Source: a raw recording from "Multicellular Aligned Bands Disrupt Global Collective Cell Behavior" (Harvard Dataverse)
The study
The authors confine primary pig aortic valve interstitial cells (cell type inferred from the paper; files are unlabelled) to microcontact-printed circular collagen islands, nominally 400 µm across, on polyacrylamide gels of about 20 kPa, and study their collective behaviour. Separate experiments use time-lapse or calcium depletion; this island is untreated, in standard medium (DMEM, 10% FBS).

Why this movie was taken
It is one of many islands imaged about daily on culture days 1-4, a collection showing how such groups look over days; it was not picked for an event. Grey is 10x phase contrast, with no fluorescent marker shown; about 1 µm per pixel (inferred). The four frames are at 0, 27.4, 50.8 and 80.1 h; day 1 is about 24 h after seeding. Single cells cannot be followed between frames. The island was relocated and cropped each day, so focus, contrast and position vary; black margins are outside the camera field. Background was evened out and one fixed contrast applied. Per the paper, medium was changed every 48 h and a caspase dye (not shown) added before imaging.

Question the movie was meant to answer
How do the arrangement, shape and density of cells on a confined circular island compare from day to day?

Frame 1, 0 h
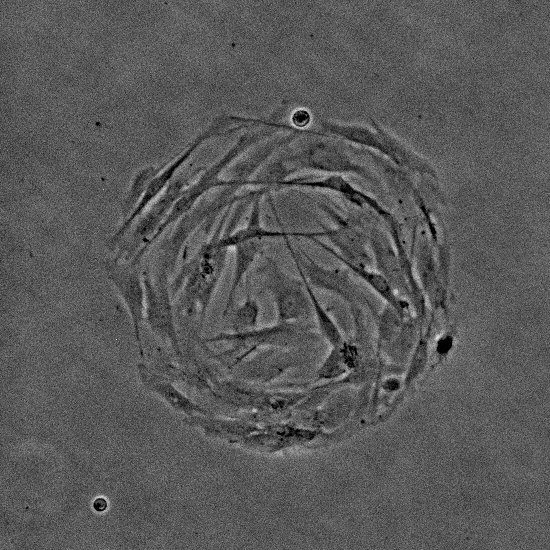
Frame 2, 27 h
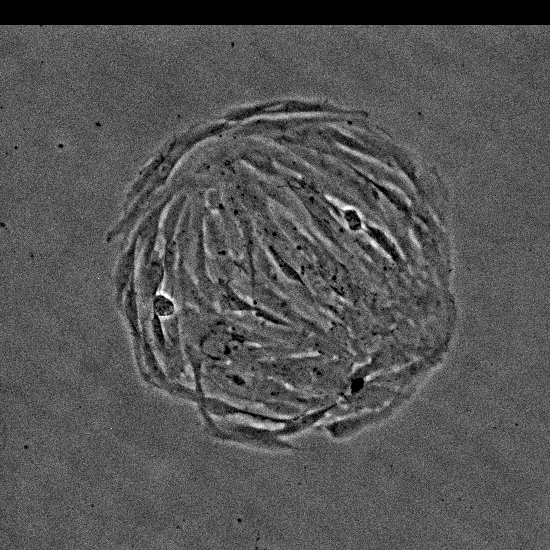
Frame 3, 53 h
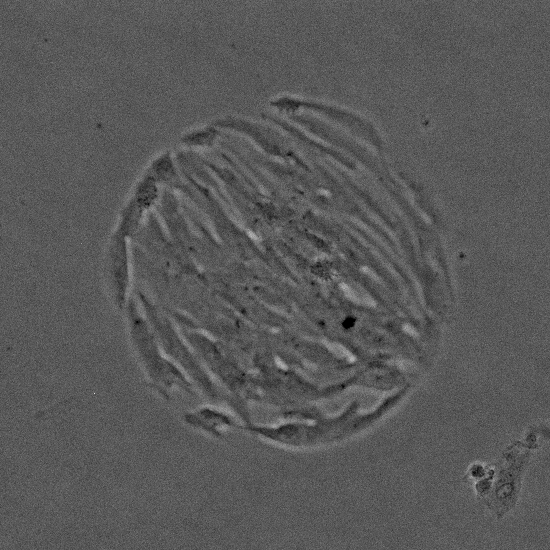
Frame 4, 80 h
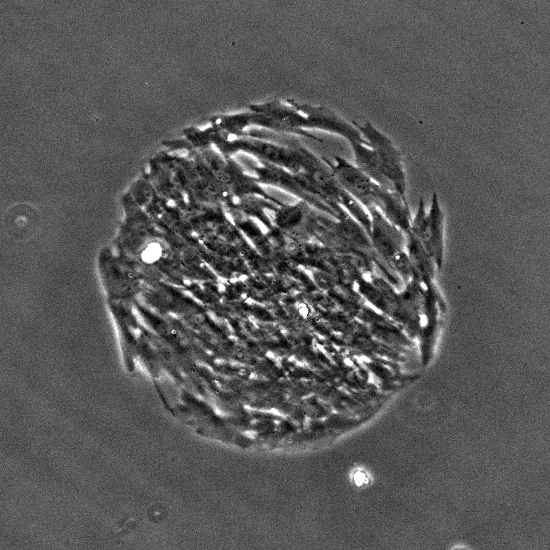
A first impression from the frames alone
Sheet splits along its own axis into lens-shaped gaps while the outline mostly holds. At 80 h several smooth, bright-edged gaps, elongated along the cells, lie between nearly parallel spindles on one flank only. The largest look as featureless as bare gel. The rim outside them is still mostly attached, so the loss of cohesion is internal and side to side. According to the notes, two of three siblings instead drew back at the edge near the ends of the axis. Parallel cells may transmit pull well end to end but hold each other weakly sideways, so a contractile stream could tear its neighbours off laterally. Cell death, or very thin lamellae that look empty in phase contrast, could also produce the appearance.

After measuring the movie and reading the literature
Slit-like gaps between parallel cells on day four
On day four, one disc of heart-valve cells has slit-like spaces lying along its cells, only one of which looks like bare gel, and four daily snapshots cannot show whether the sheet was pulled apart sideways or the cells simply narrowed, thinned or moved.

The decisive tests of a sideways tear (time-lapse, membrane and junction labels, forces) cannot be run on four daily snapshots, so the cause is unknown.

Valve interstitial cells are spindle-shaped and line up on these islands over days. At 80 h, smooth bright-edged spaces lie between parallel cells on the upper right of this island. Of the three widest, one has a core like bare gel: gap A, residual 1.7 against 0.8-2.0 for gel and at least 4.5 for 95% of the interior. Other positions in A do not match gel (3.4 and 5.9), and the other two gaps fail, because phase halos or cell material fill them. A blind scan also picked out A as the largest gel-like patch in this frame, plus one small unexplained patch elsewhere. The scan finds a sibling's retracted bare area, but it also accepts the day-1 centre of island 5-1, where thin spread cells are visible. A thin lamella in A is therefore not excluded.

The outline is still nearly round (1.003 of a fitted circle, approximate), with a notch at the right. The gaps are not confined to one flank: slits and a pale pocket occur lower left.

Timing is partly recoverable. The 51 h image has about a third of the contrast and already shows pale bands between parallel cells. When the 80 h image is degraded to match, A is still recognisable by eye, and no equally wide lens appears there at 51 h. So A probably opened or widened between visits; the smaller slits cannot be dated.

By eye, slits occur in three of three siblings, but none has an established gel-like floor. In 26-2 and 25-1 they sit beside strong edge retraction, so slits and edge failure coexist; this island does not show a separate mode of failure.

The simplest account is that cells narrowed, drew in or moved while the rim held. Spaces between parallel spindles are elongated along them whatever the cause, so their direction says nothing about weak sideways cohesion. Cell loss is possible; the caspase images are absent.

The source paper is about aligned bands (title), but its text was unavailable. The nearest opened paper reports fibroblast discs retracting on soft substrates (PMC8478414); hole formation in monolayers is also modelled in print (PMC13469578). What is left as new is one possible sideways opening in one of four islands, a modest lead for time-lapse.

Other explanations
Not mutually exclusive.
1) Thin lamellae look empty in phase. For: B and C fail the gel test; visible thin cells in day-1 5-1 pass it. Against: A's core matches gel at the best-contrast visit. ~0.35 for most gaps, ~0.25 for A.
2) Optics make old spaces look new. For: contrast nearly threefold higher at 80 h; pale bands at 51 h. Against, for A: it stays recognisable when degraded. ~0.4 for the small slits, ~0.15 for A.
3) Cell death or extrusion. For: bright round bodies, and a dark body beside C. Against: no visible debris in A. Caspase images not supplied. ~0.15.
4) Active tearing by a contractile stream that is weak sideways. For: location beside a dense band. Against: no force, junction or time-lapse data; orientation alone does not discriminate. ~0.15.

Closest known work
Nearest opened: PMC8478414 (passages), rat embryonic fibroblasts on circular patterns; on soft substrates the monolayer retracts to the centre. Same: confined contractile fibroblast-like discs. Differs: whole-sheet retraction and radial edge alignment; no slits in the passages read.
PMC13469578 (passages): simulated spontaneous holes that grow when border cells lie tangential; it also notes earlier simulations with sub-cell gaps from elongation lowering effective packing. Same: internal openings edged by aligned cells. Differs: epithelial model, extensile, low friction.
PMC13274700 (passages): aligned 3T3 sheets contract most along the director after peeling. Same: aligned contractile sheet. Differs: tears come from handling.
PMC7614076 (Sonam et al., epithelial stability): tried, not open.
Left as new: only a possible sideways opening in a confined, aligned valve-cell disc, seen in one gap.

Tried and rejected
Threshold gap detector: marks 35-46% of each tested island, so its orientation values (main upper-right regions 1-8 degrees from local direction) are not used as evidence. Seeded size measurement leaked; sizes are by eye. First outline fit failed, redone in a check. The blind gel scan is usable at 80 h for wide gaps only.
Tests needed and not possible: time-lapse from 51 to 80 h, membrane and junction labels, caspase images, traction, and gap position against axis over many islands.
Data handling: frames are background-divided and at one fixed contrast; saturation is 1.65%. That and phase halos can exaggerate bright slit edges and fill B and C, but A's flat core next to its dark neighbours is unlikely to come from it. Daily cropping hides the opening itself.

